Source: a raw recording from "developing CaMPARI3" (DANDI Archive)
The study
To develop CaMPARI3, the authors expressed CaMPARI1 and candidate variants in mice with viral vectors and compared them by two-photon imaging of the living visual cortex. Violet light converts CaMPARI permanently from green to red while calcium is high; its fluorescence also dims reversibly when it binds calcium.

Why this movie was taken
It is one of many recordings made to compare variants. CaMPARI1 variant 14, delivered by retro-orbital injection of a PHP.N-capsid virus; mouse phpV14-4, 150 µm deep by the recording's name, 950 nm excitation, during visual stimulation (type and timing not stored). Left: fluorescence; active neurons get darker. Right: same area, the fall below each pixel's 85th percentile in this clip, in noise units (1 black, 15 white), so a calcium rise lights up. 150 frames, 0.4 s apart (12 raw frames averaged), 0 to 59.6 s; a 172x172 px crop of a 512x512 field, enlarged 2-fold and smoothed in time and space. Crop and excerpt were chosen using the authors' traces, so not a random sample. Scale not recorded. Faint flickering mottle is noise; motion and bleaching were not corrected, and movement, stray light or vessel shadows can also show.

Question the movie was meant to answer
Does the sensor's fluorescence change during visual stimulation, and if so where, when and how reversibly?

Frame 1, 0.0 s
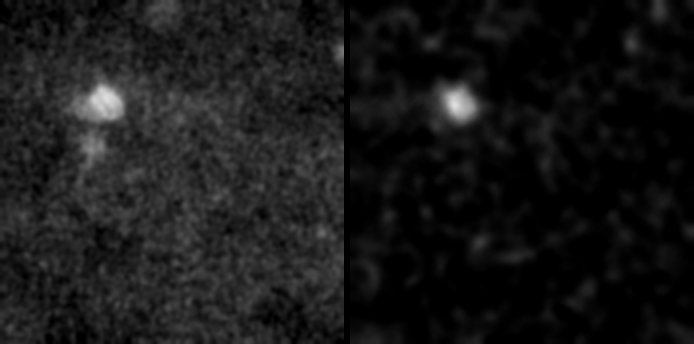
Here a neuron of mouse visual cortex, probably in upper layer 2/3 given the 150 µm depth, reports its own calcium through CaMPARI1 variant 14. In cortical neurons, synaptic drive causes spikes, voltage-gated channels let calcium into the soma, and pumps and exchangers clear it over hundreds of milliseconds to seconds. CaMPARI joins calmodulin and its target peptide to a photoconvertible protein; calcium binding dims the green form reversibly, while conversion to red also needs violet light. This recording therefore tests the reversible dimming: which cells dim during visual stimulation, and whether they recover.

Expression looks sparse: one compact, strongly labelled body, probably a soma, has a fainter labelled structure beside it, over weak diffuse fluorescence from neuropil or background. The strongly labelled cell already sits well below its own bright reference level, so its sensor is probably partly calcium-bound and the neuron active as the clip opens. The deficit fills most of the body, as a somatic calcium rise would, whereas the fainter neighbour and surrounding tissue show little beyond noise. A small focus shift could also dim one bright cell, and the reference comes from the whole clip, so only recovery and repeated dimming in later frames can strengthen the calcium reading.

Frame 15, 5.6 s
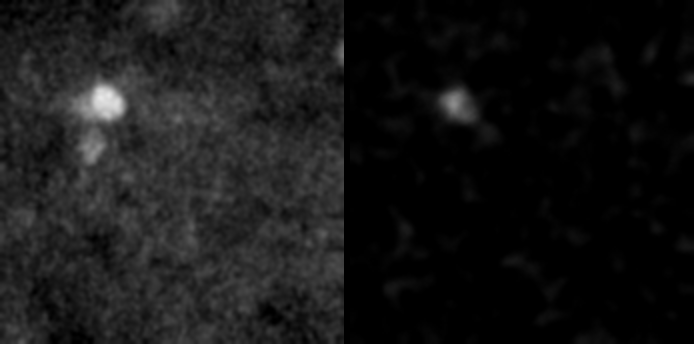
The strongly labelled neuron's calcium probably climbs a little further, then falls, and the sensor recovers with it. The cell's dimming deepens to its maximum near 2.0 s, then shrinks, with a pause between about 4.4 and 5.2 s, to roughly 60% of that maximum by 5.6 s, while the soma itself brightens in place. This recovery supports reversible calcium unbinding and argues against bleaching, which would not reverse.

The likely sequence is a burst of spikes that began before the clip and tapered off around 2 s, after which pumps and exchangers lowered calcium and calmodulin let go of its target peptide. The return is unfinished after more than 3 s. Purified CaMPARI1 releases calcium slowly, at 0.29 per second or a time constant near 3.4 s (PMC6202339), so slow release could explain this even if firing has stopped; weaker continued firing is the alternative, and variant 14 may differ.

The surrounding tissue brightens only about 5% while the soma brightens about 15%, so a field-wide light change can account for a minor part at most. A slow focus drift affecting mainly the bright cell remains possible, and without stimulus timing the response cannot be tied to vision.

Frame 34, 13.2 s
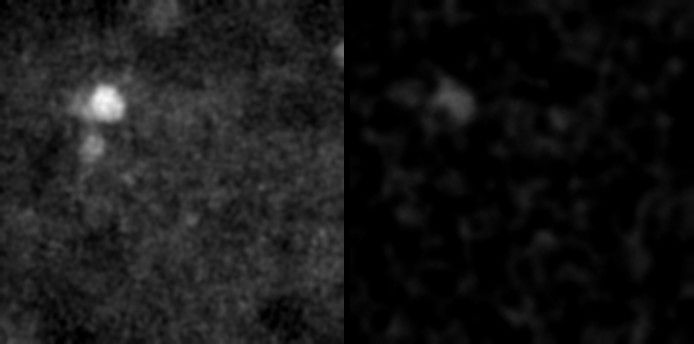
The neuron has largely finished clearing its calcium and now rests on a brighter plateau. About 70% of its peak dimming has gone by 8.0 s, about 6 s after the peak, and the soma then varies around that level in place. That return shows that most of the sensor's calcium-dependent dimming was reversible, as expected when calmodulin releases calcium and its target peptide. A smaller shortfall from the cell's bright reference remains, so some sensor may still be calcium-bound.

Somatic calcium after a brief burst usually falls within a second or so, so the long tail probably reflects slow calcium release by the sensor, firing that tapered off, or both.

From 9.6 to 13.2 s a weak deficit comes and goes over the soma, strongest near 10.8 s, where the cell loses less than 5% of its fluorescence. Occasional spikes could cause this, but the fainter neighbour dims by about as much at the same moment, and the dimming that begins again at 13.2 s accompanies a similar loss across the tissue. Movement or a light change is therefore at least as likely, and I would not count a second response. A second strong dimming is still needed to argue against focus drift.

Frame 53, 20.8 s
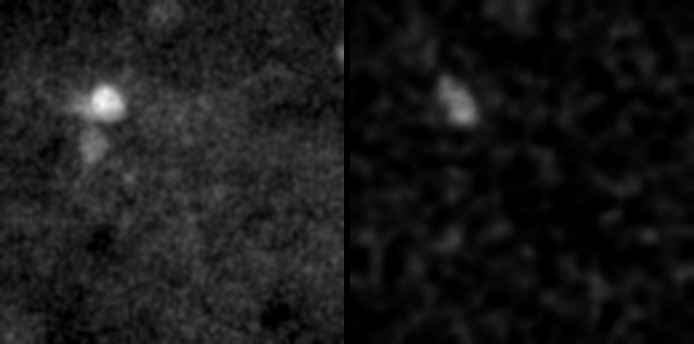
The neuron probably has a brief, small calcium rise, then joins a loss of brightness shared with its surroundings. Around 14.0 to 14.4 s a compact deficit fills its soma, which loses about 7% of its fluorescence. The surrounding tissue also dips by about 3%, slightly earlier, but the fainter neighbour hardly changes, so roughly half of the soma's dimming is its own, as a few spikes would produce. Most of it is gone between 15.6 and 16.4 s. So small an event, mixed with a light change, says little about how fast the sensor releases calcium. At 18.4 s almost no deficit remains and the tissue is also bright.

The soma dims again from 19.2 to 20.8 s. Renewed firing could contribute, but the soma and the fainter neighbour each lose about 12% after 18.4 s, and the whole tissue about 9%. The deficit is also a slanted band, strongest at the soma's lower edge and reaching past its upper edge, while the neighbour looks broader and more blurred. A field-wide light change with a small tissue or focus shift explains this step better than calcium. The 14.4 s event is modest support for repeated reversible dimming, far weaker than the opening response.

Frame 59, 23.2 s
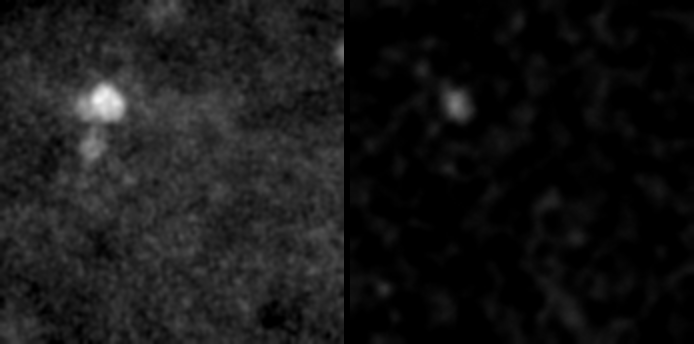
The neuron probably goes through a second, modest calcium rise, but a loss of light across the field makes it look larger. The soma's dimming deepens to about 21.6 to 22.0 s, when it is some 14 to 18% below its 18 s brightness, and about two-thirds of the deficit remains at 23.2 s. The tissue and the fainter neighbour reach their own minima at nearly the same time, about 9 to 10% down, so half or more of the soma's fall is shared. The remainder would fit a short run of spikes bringing calcium in faster than pumps and exchangers remove it.

The soma brightens by about 7% between 22.0 and 23.2 s, but so, nearly, does the tissue, so calcium clearance is not yet shown. The band reaching past the soma's upper edge fades first, leaving a compact deficit within the soma by 22.8 s. The fainter neighbour, blurred at 20.8 s, is more compact by 22.0 s, when the soma is still strongly dimmed. Dimming that outlasts the blur and exceeds the shared loss favours some calcium, although a focus shift could still account for part of it. The neighbour's own dimming matches the tissue, so it shows no calcium signal.

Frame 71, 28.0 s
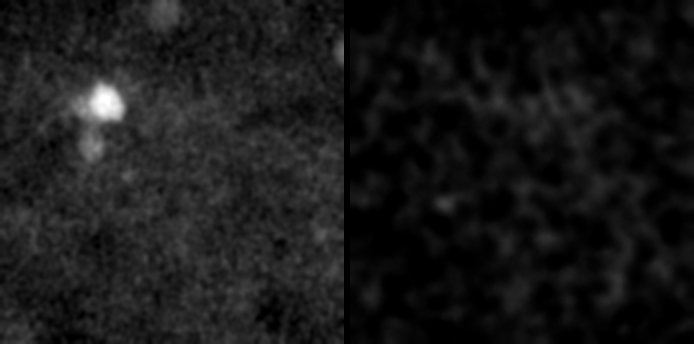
The neuron's sensor returns to its bright state, but much of this brightening is shared with the whole field, so only part of it shows calcium being cleared. A compact deficit still fills the soma at 24.0 s, is almost gone by 24.8 s and is absent from 25.6 s, with the soma brightest near 26.8 s. It gains at least 20% from 23.2 s, while the surrounding tissue and the fainter neighbour each gain about 12%. The remainder fits extrusion followed by calcium unbinding from calmodulin, but its time course cannot be read cleanly.

After 26.8 s the light falls abruptly: by 28.0 s the tissue, the neighbour and the soma have all dimmed, and a noise deficit returns across the field while the soma keeps only a trace because it starts so bright. Brighter structures lose more in proportion, as a change in light or optical shading would produce. Blood-vessel changes do alter apparent fluorescence of even a calcium-insensitive protein in this layer (PMC12119086), and focus changes are also possible; a coordinated neuropil calcium change is unproven. My first reading of a quiet field near the soma does not hold here, and the fall around 21.6 s shared much of this modulation.

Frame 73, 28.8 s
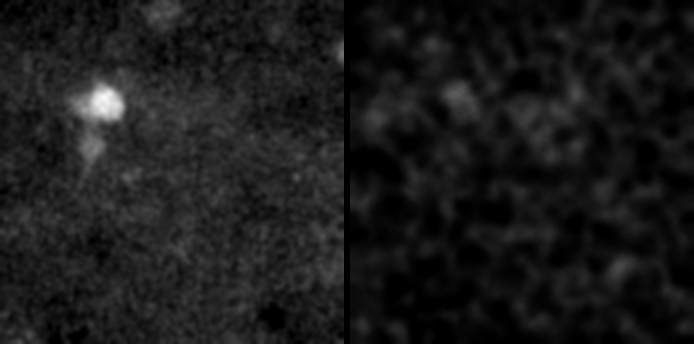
The neuron may be starting another small calcium rise inside a loss of light shared by the whole field. Its soma dims from 28.0 to 28.8 s, and by 28.8 s a weak deficit covers much of it. Up to 28.4 s the tissue and the fainter neighbour are dimming too, which is enough to explain the soma's change. From 28.4 to 28.8 s the tissue levels off while the soma loses a few percent more, so a spike or two may now be binding calcium to part of the sensor. That extra step is too small to separate from a slight shift of the imaged plane.

Meanwhile the fainter neighbour becomes more tapered, with a thin process, probably a neurite, emerging from its far side, and the strongly labelled cell's flank looks more drawn out. Calcium-driven dimming would not reveal a process, so these changes suggest that a slightly different depth is now in focus. They also suggest that the neighbour is a small labelled cell or a piece of dendrite. If the soma's dimming deepens while the tissue and these outlines hold steady, calcium becomes the better reading.

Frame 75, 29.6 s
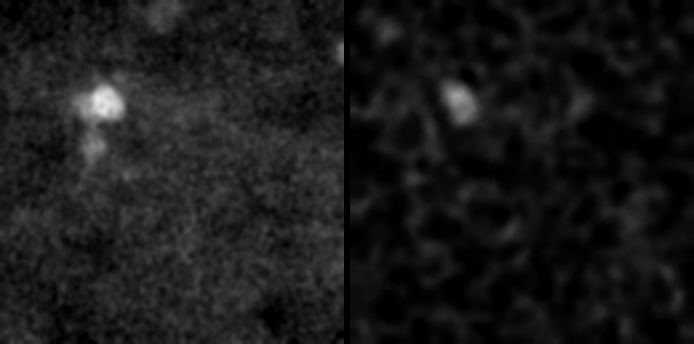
The neuron now probably has a genuine third calcium rise, as renewed spiking opens voltage-gated channels and calcium enters faster than pumps remove it. The deficit strengthens at each step from 28.8 to 29.6 s and stays compact within the round soma, which dims visibly, while the patches in the surrounding tissue fade. A field-wide light loss would not do this. The climb over about a second fits a short run of spikes adding calcium, although averaging and smoothing blur the true onset.

At 28.8 s I gave a focus shift equal weight; calcium is now the better reading, because the neighbour keeps its tapered outline to 29.2 s while the soma already dims further. Some movement persists, however: by 29.6 s the neighbour's process is less distinct and a thin deficit runs along its flank, more like a displaced edge than a calcium signal. The response is still growing, so its peak and reversibility remain open.

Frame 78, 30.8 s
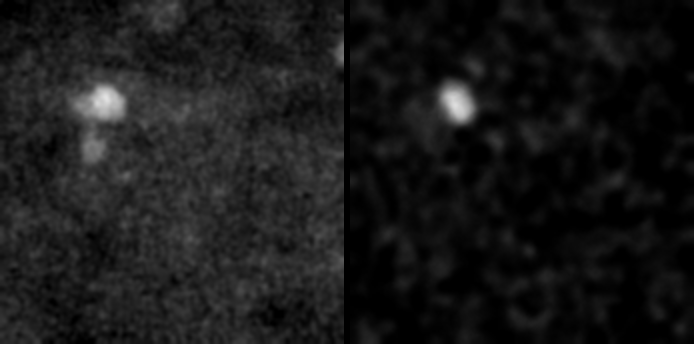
The neuron's third calcium rise keeps growing and is now slowing towards a plateau, as if continued spiking brings calcium in about as fast as pumps and exchangers remove it. The soma's dimming deepens clearly from 29.6 to 30.4 s and only slightly more by 30.8 s. It also evens out, from strongest in the upper part to nearly uniform across the body, as expected when calcium fills the soma. The slowing could equally mean that spiking has stopped and the sensor lags, so the peak is not yet certain.

The surrounding tissue becomes quieter as the soma dims further, which again argues against a field-wide light loss. The thin deficit along the neighbour's flank fades, consistent with the displaced edge I suspected. The neighbour is now compact, with its process no longer clear, so a small focus change may still contribute, but calcium remains the better reading. Reversibility of this response is still untested.

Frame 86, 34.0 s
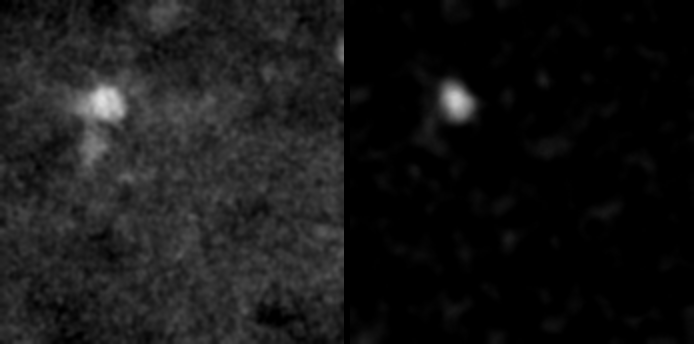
The neuron's calcium probably rises in a second step and then starts to fall, as if renewed spiking briefly overtook extrusion before slackening. The soma's dimming eases slightly from 31.2 to 31.6 s, deepens from 32.0 s to a maximum near 32.8 s, and by 34.0 s has dropped to a little below its 30.8 s level as the cell brightens. The easing at 31.6 s comes with a brightening of the whole tissue, so it does not show calcium falling; the slowing I noted at 30.8 s was at most a pause. The further dimming to 32.8 s is about 10% of the soma's fluorescence against about 3% in the tissue, so most of this step belongs to the cell.

The tissue also brightens from 32.8 to 34.0 s, by about 6% against 10% in the soma, so over half of the apparent recovery may be shared and the cell's own reversal has barely begun. Much of the sensor is probably still calcium-bound. The strong deficit that remains in the soma at 34.0 s, with bright, quiet surroundings, favours calcium.

A faint arc of deficit runs from the soma towards the neighbour, which regains its tapered process. A calcium rise in a proximal dendrite could look like this, but a small tissue or focus shift is more likely.

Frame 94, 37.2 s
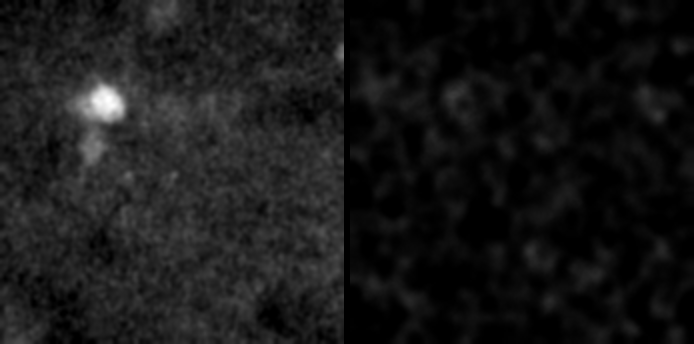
The neuron clears the calcium from its third rise, and its sensor returns to the bright state, as expected if firing stopped and extrusion outpaced entry. The soma's dimming eases by 34.4 s, drops to about half of its 34.0 s level by 35.2 s, then fades to a trace at 36.0 s and nothing distinct by 36.8 s. Over 34.0 to 36.4 s the soma brightens by more than 20% while the surrounding tissue and the fainter neighbour change by only a few percent, so this is the clearest reversal so far and answers the question left open at 30.8 s. Recovery takes about 3 to 4 s from the 32.8 s peak. That is close to the pace at which purified CaMPARI1 releases calcium (time constant near 3.4 s, PMC6202339), so sensor unbinding alone could set it, although residual firing and variant 14's own kinetics are unknown.

The arc toward the neighbour disappears by 35.2 s as the neighbour becomes more compact, so movement remains likelier than dendritic calcium.

At 37.2 s a weak deficit covers the whole field, including a patchy ring over the soma. The soma dims no more than the tissue in proportion to its brightness, which suggests a light or focus change rather than new firing.

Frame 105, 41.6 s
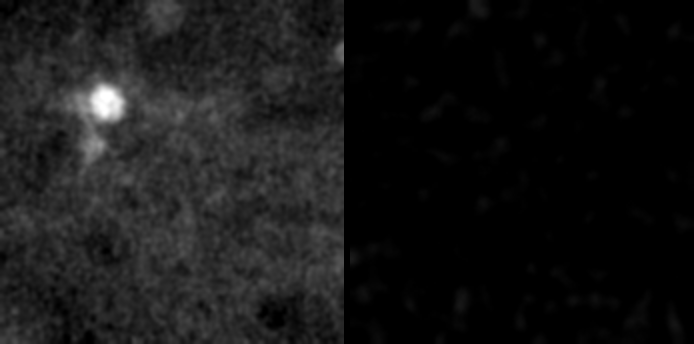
The neuron stays mostly at rest, with its sensor near the low-calcium bright state and no response comparable to its third rise. A weak deficit lingers over the soma from 38.0 to 40.8 s, waxing and waning only slightly, and by 41.6 s it has gone and the cell is about as bright as it gets. Occasional spikes could keep a little calcium on calmodulin. At 37.2 s I favoured a light or focus change alone, but at 40.8 s the deficit remains in the soma while most of the surrounding tissue is quiet, so slight residual or renewed activity is possible.

The last step cannot be read as calcium clearance alone, because nearly the whole field loses its deficit at 41.6 s. The neighbour also goes from rounded near 39 s to tapered again, which suggests a change in focal depth. Full brightness nearly 9 s after the 32.8 s peak confirms again that the strong dimming was reversible.

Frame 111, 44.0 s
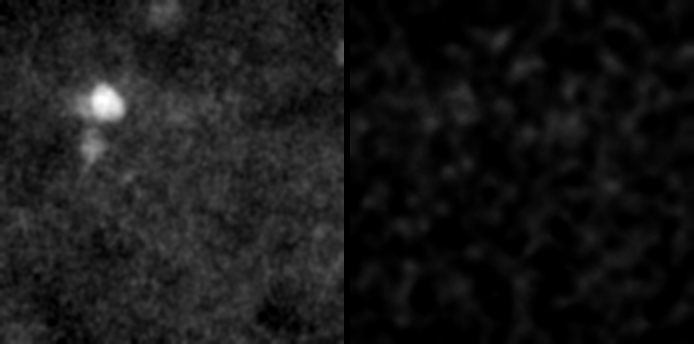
The neuron stays at rest, with its sensor near the low-calcium bright state and no spiking large enough to detect. Its soma holds near full brightness from 41.6 to about 43.6 s with essentially no deficit, which supports the reading that calcium from the third rise has been cleared.

A faint deficit then builds throughout the surrounding tissue, from almost none at 42.0 s to a clear patchy mottle at 44.0 s. The soma dims over the same period and by about the same proportion, roughly 8%; its deficit appears only at the end because it starts above its reference level. A firing neuron would lose more than its surroundings, as this one did in its third rise, so I would not count this as a fourth response. A light or focus change is likelier, especially as the neighbour looks more separate from the soma and the soma's outline shifts slightly. Synchronous calcium entry into labelled neuropil could also dim the background, but nothing here distinguishes it. Deepening confined to the soma would be needed to infer renewed spiking.

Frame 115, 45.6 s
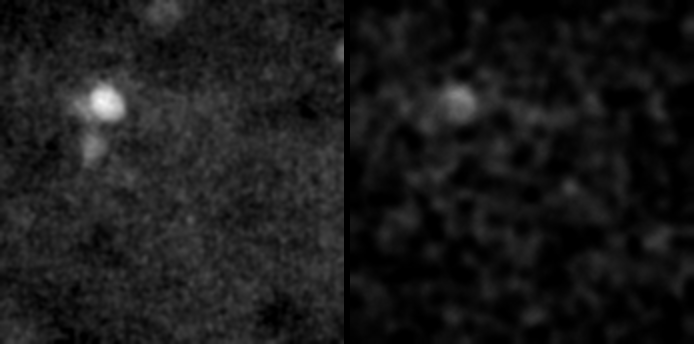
The neuron probably begins a fourth calcium rise, with renewed spiking bringing calcium into the soma faster than pumps and exchangers remove it. Its deficit strengthens at every step from 44.0 to 45.6 s, growing from a patchy narrow area into a compact disc that fills the soma, while the cell itself dims by about 8%. The surrounding tissue loses about 3%, so most of this step is not the field-wide light loss seen at 44.0 s. The steady climb over more than a second suggests several spikes or a growing spike rate rather than one spike.

The evidence is weaker than for the third rise, because the fainter neighbour dims by nearly as much as the soma in this interval and loses its taper, while the soma looks slightly rounder. Some focus shift therefore overlaps and could account for part of the dimming. The deficit is strongest in the soma's upper part, as early in the third rise, which could reflect uneven calcium or sensor, or a displaced edge. The response is still weak and growing, so neither its peak nor its reversibility is known.

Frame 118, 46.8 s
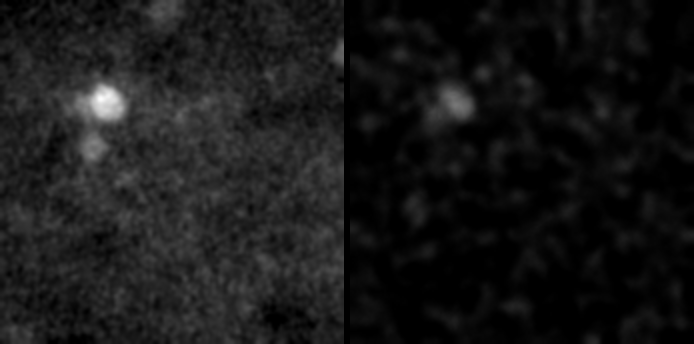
The neuron's fourth calcium rise probably levels off, as if calcium entry and extrusion have come into balance, and it has not clearly begun to subside. The soma's deficit strengthens a little to about 46.0 s, holds nearly level at 46.4 s, and looks weaker by 46.8 s. But the soma brightens by only about 3% after 46.0 s, while the surrounding tissue brightens by about as much and loses most of its mottle. A shared brightening therefore accounts for the whole decline, and calcium may still be near its peak. The dimming is far smaller than in the third rise, so fewer spikes are likely, and about half of it is shared with the tissue.

The deficit left in the soma while its surroundings go quiet still favours calcium there.

The deficit also changes from a round disc to a slanted oval, with a faint patch on the flank toward the neighbour, which itself becomes rounder. A small tissue or focus shift explains this better than dendritic calcium, and it weakens any reading of where calcium is highest within the soma.

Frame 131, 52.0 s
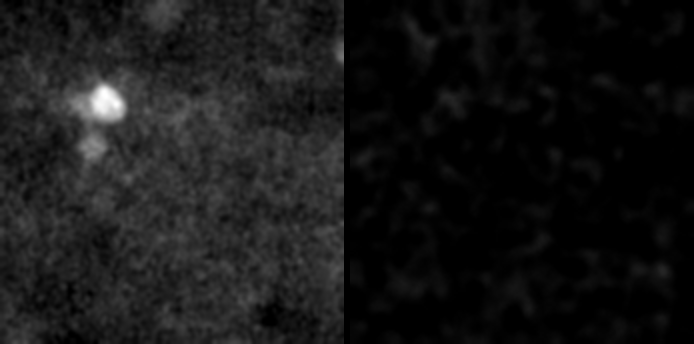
The neuron probably clears the calcium from its fourth rise, and its sensor returns close to the low-calcium bright state, as expected if firing stopped and extrusion took over. The soma's deficit eases only slightly by 47.6 s, in step with the tissue, then falls quickly to a minimum near 48.8 s as the cell brightens by about 10%. The tissue barely changes during that step, but the hazy flank brightens as much as the soma and the fainter neighbour about half as much. Part of the step is therefore probably a focus shift. It is also faster than purified CaMPARI1 releases calcium (time constant near 3.4 s, PMC6202339), so it does not show that this variant lets go of calcium within a second.

A weak deficit returns to the soma by 49.6 s, strengthens slightly at about 50.0 to 50.4 s and is fading by 52.0 s. A few spikes could do this, but the fainter neighbour dims by as much as the soma, and the deficit is crescent-shaped, then hooks toward the flank, while the neighbour's process appears clearly at 49.6 s and fades afterwards. A small focus shift is at least as likely, so I would not count it as a fifth response.

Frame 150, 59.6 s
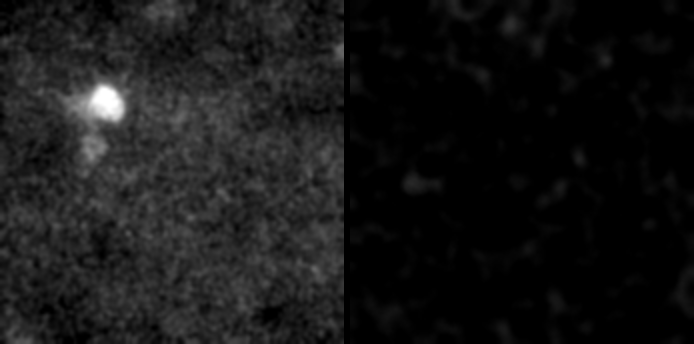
The neuron returns to rest and stays there, with calcium extruded and most of its sensor in the bright, low-calcium state. The trace of deficit in its soma is gone by 53.2 s as the cell brightens, and none reappears through 59.6 s. The surrounding tissue also loses its deficit by 54.4 s, so field brightening adds to this last step. At 56.0 s a weak mottle returns to the surroundings, and the soma dims with them by about 5%; it shows no deficit only because it remains above its reference. The neighbour's taper and process still vary, suggesting small focus changes.

Over the minute, this one cell shows two strong dimmings, near 2 and 32.8 s, which far exceed any change in the tissue and reverse within seconds. Those near 21.6 and 46 s are weaker, and about half of each is shared with the tissue. Irregular bursts of spikes are the likeliest cause of the cell's own part. At matched tissue brightness the resting soma is also several percent brighter now than at 8 s, while the neighbour is not, so resting calcium may have fallen or the depth drifted. That argues against appreciable bleaching or permanent conversion. Without stimulus timing, the responses cannot be called visual.

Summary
Spikes in a cortical neuron open voltage-gated channels and let calcium into the soma, and pumps and exchangers then remove it. CaMPARI1 variant 14 dims while calcium holds calmodulin on its target peptide and brightens on release. One strongly labelled neuron shows this cycle clearly twice. It is already dimmed at 0 s, is darkest near 2 s and has regained most of its brightness by 8 s. The other strong response begins about 28.8 s, deepens in two steps to 32.8 s and clears by 36.8 s. Weaker dimmings near 14, 21.6 and 46 s are probably partly calcium, but about half of each is shared with the surrounding tissue, whose brightness rises and falls by up to about 15% (percentages assume an estimated camera offset). That shared modulation also explains the soma's changes near 28.0, 37.2 and 44.0 s. The cell is at rest from 53.2 s and ends bright. Irregular spike bursts are the likeliest cause of the cell's own dimming. The fainter neighbour shows no clear response.

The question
Partly answered. The sensor's fluorescence does change reversibly in one soma. From 28.4 to 30.8 s the soma loses about 16% while the tissue brightens slightly and the neighbour is steady, and from 34.0 to 36.4 s it regains more than 20% with little change around it. Beyond the tissue's own changes, the two strong dimmings reach about 15 and 20%; the 21.6 and 46 s dimmings exceed the tissue by only some 5 to 10%. The 44.0 s frame is a useful contrast, since soma and tissue dim by the same proportion. At 59.6 s the soma is bright with no deficit, so bleaching or lasting conversion cannot explain the dimming. Without stimulus timing, a link to vision cannot be tested. One selected cell, with uncorrected motion and light changes, cannot rank this variant either.

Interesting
1. The cleanest recovery, after 32.8 s, takes about 3 to 4 s. Purified CaMPARI1 releases calcium with a time constant near 3.4 s (PMC6202339), so the sensor alone could set this pace, with firing ending sooner. Moderately sure, since variant 14's kinetics are unknown and the quicker return near 48 s is mixed with movement. Simultaneous patch recording would separate spikes from sensor kinetics.

2. Small dimming of a bright cell can mimic activity when the whole field darkens, because a bright soma loses more in absolute terms than its dim surroundings. Shading by blood vessels is one candidate, known even for calcium-insensitive GFP in this layer (PMC12119086); light, focus and neuropil calcium are others. Sure of the shared change, unsure of its cause. A calcium-insensitive second label would distinguish them.

3. The resting soma brightens slowly: at similar tissue brightness it is several percent brighter near 58 s than at 8 s, while the neighbour hardly changes. CaMPARI1 binds calcium tightly (dissociation constant about 135 nM, PMC6202339), so a falling resting calcium could do this, but so could a depth drift. Low confidence. Longer recordings with a depth reference would test it.

